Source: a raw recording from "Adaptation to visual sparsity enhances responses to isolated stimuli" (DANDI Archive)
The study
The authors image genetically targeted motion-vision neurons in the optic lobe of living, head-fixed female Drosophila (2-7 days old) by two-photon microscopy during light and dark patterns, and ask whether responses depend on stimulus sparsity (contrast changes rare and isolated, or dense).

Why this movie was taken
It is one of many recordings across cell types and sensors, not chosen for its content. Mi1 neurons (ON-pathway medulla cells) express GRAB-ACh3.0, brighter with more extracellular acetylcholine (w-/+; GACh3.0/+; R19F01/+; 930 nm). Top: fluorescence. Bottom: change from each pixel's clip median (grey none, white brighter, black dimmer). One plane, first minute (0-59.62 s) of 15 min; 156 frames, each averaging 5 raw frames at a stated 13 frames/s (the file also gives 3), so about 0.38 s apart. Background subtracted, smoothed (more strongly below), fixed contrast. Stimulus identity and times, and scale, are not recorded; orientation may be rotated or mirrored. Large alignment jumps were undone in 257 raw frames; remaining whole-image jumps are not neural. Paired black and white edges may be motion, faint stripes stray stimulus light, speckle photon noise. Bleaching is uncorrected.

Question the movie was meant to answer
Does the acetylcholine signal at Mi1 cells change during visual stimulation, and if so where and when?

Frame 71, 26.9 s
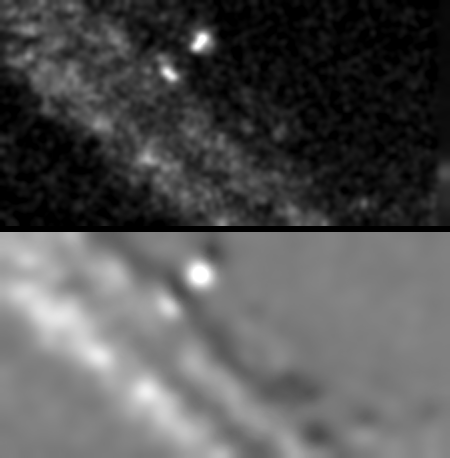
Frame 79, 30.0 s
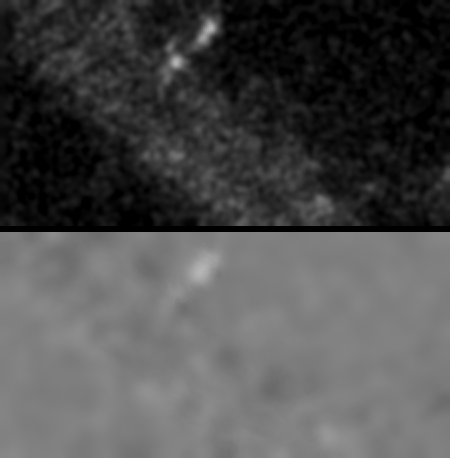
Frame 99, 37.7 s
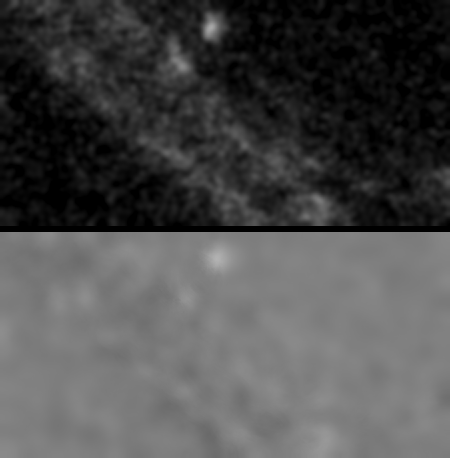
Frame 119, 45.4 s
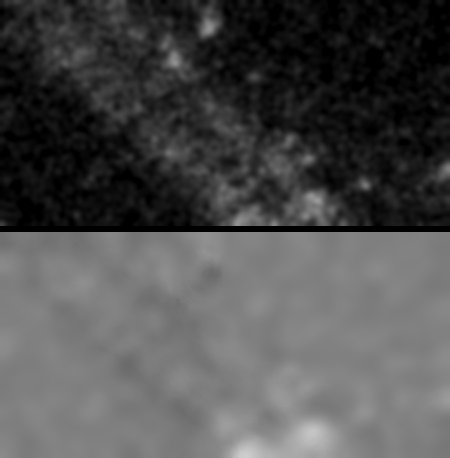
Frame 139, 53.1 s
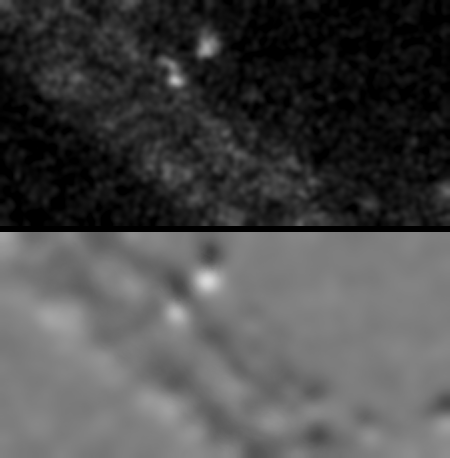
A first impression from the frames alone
Acetylcholine travels along the Mi1 columns as a compact wave, in both directions. Seen: four times (about 26.5-28.1, 38.5-39.2, 45.4-46.5 and 55.8-56.9 s) a local excess moves along the band over two to four frames, with the two strips in step. The order is away from the spots, toward, toward, away. At 45.4-45.8 s tissue near its usual place shows the excess first at the far end of both strips, then farther along. Established: medulla columns are retinotopic. Inference: extracellular acetylcholine stays local enough to map a moving edge or object, and does not blur into one layer-wide pool. Notes report similar timing in other flies. The stimulus is not recorded.

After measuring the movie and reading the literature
Acetylcholine signal sweeps along fly visual columns
In one living fly's visual system, a brief rise in the acetylcholine signal at Mi1 cells ran along the row of columns in about one second, four times and in alternating directions, most likely because something moved across the fly's view; two of four other flies showed similarly ordered sweeps by a strict test.

Mi1 cells repeat once per column, and neighbouring columns view neighbouring points in space (established; columns also). A moving object should therefore activate them in order. The question is whether acetylcholine reported at their surface keeps that order. The stimulus log and an acetylcholine-insensitive sensor, the deciding tests, were not available.

In this fly it does. After rigid registration, space-time plots show four clean streaks in both strips. Fluorescence rises by about half, and the rise crosses the visible band in roughly 0.6 to 1.1 s. The first and last sweeps run from upper-left to lower-right; the two between run back. With non-overlapping positions, all 8 strip-events stay strongly ordered, while the near-synchronous 2 s pulses earlier in the movie do not show such delays.

Tissue movement is a poor explanation. Band brightness is unrelated to displacement size, frames displaced as far show no sweep, band texture is unchanged and the dark background stays flat. Axial movement itself was not measured.

Repeats are weaker than the timing suggests. All four other GRAB flies have events at roughly these times, though the timing match is borderline in one (5.2% of shifted controls). Strict order holds in only two of the four, in 3 of 16 events. In those the first two events have the same directions as here where significant. The two flies without strict order are also the two that barely move, so they support shared timing but not order. A path oblique to the imaged row could explain this, but that is inference. Mi1 calcium in one fly sweeps in both directions in four of four windows, on another schedule.

So the observation is right, and a stimulus-evoked retinotopic sweep is the best reading for this fly, though largely expected. The stronger claim, that acetylcholine does not blur between columns, is not shown. Each frame lasts 0.38 s, and simulated sources from 10 to about 150 px give the width seen. The sweeps exclude one layer-wide pool, not spread over several columns. One patch in one fly (16123826, about 20-23 s) is 35-50 px wide in both strips, perhaps one to two columns, given a 24-27 px texture. That is a single event of unknown cause.

The source paper could not be read; its abstract mentions none of this. The nearest opened study uses edges moving in four directions and Mi1 calcium; another resolves acetylcholine by mushroom-body compartment. What is left as new is an ordered sweep seen with an acetylcholine sensor, with its source untested.

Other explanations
1. Tissue tilt or z-motion. Against: timing shared across flies, sweeps absent in equally displaced frames, texture preserved. For: axial motion is unmeasured; frames 102 and 146-148 are displaced about 26 px. The sweeps at 71-73 and 119-121 have no such jump. About 3%.
2. Stimulus light leak. Against: flat dark background, delay along the tissue axis. About 1%.
3. Self-propagating or diffusing acetylcholine wave. Against: timing shared with other flies, both directions, decay in 1-2 frames. About 3%.
4. Sensor change unrelated to acetylcholine (pH, calcium-linked autofluorescence). Not tested: no mutant sensor. About 5%.
5. Stimulus-driven, but by sequential patches rather than a continuous edge. Not excluded (about 20-25% within the stimulus-driven account).

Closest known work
Nearest opened: PMC13211874 (passages). It describes retinotopic input to the medulla, Mi1 GCaMP6f responses to light flashes, and T4/T5 recordings that start with ON and OFF edges moving in four directions at 20 deg/s. Same: system and a plausible matching probe. Differs: calcium, not acetylcholine.
PMC8956283 (opened, passages): GRAB-ACh in mushroom-body Kenyon cells, odour-evoked acetylcholine by axonal compartment. Same: sensor family, spatially resolved acetylcholine. Differs: region, no travelling or retinotopic sequence.
PMC6093211 and PMC7606762 (GRAB-ACh papers, ids from memory): tried, not in the open collection.
Not opened: PMC3466426 (blowfly medulla calcium), PMC6845231 (ON selectivity).
Left as new: the ordered sweep seen with an acetylcholine sensor at Mi1. None of the ten searches returned one.

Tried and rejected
- Motion and focus: rejected by displacement controls, near-motionless flies (for shared timing only, not for order) and texture.
- Stray light: rejected from dark regions and bright spots.
- Duplicated or saturated frames: no near-identical consecutive frames in the main movie; no saturated pixels in its first 20 frames.
- Processing: averaging five raw frames blurs but cannot order a sweep; the measurement uses the fluorescence panel, not the median-difference panel. One plane, so no projection. The undone alignment jumps could matter in frames 102 and 146-148 only. Only the first minute of 15 was seen, so frequency cannot be judged.
- Bleaching: removed by the local baseline.
- Estimating acetylcholine spread from sweep width: rejected by simulation.
- My earlier count of 'ordered in 4 of 4 flies': withdrawn, since overlapping bins inflated it.
- Fly 16123764 before 6 s: poor registration (minimum NCC 0.45), not used; its 50.8 s rise coincides with large displacement.

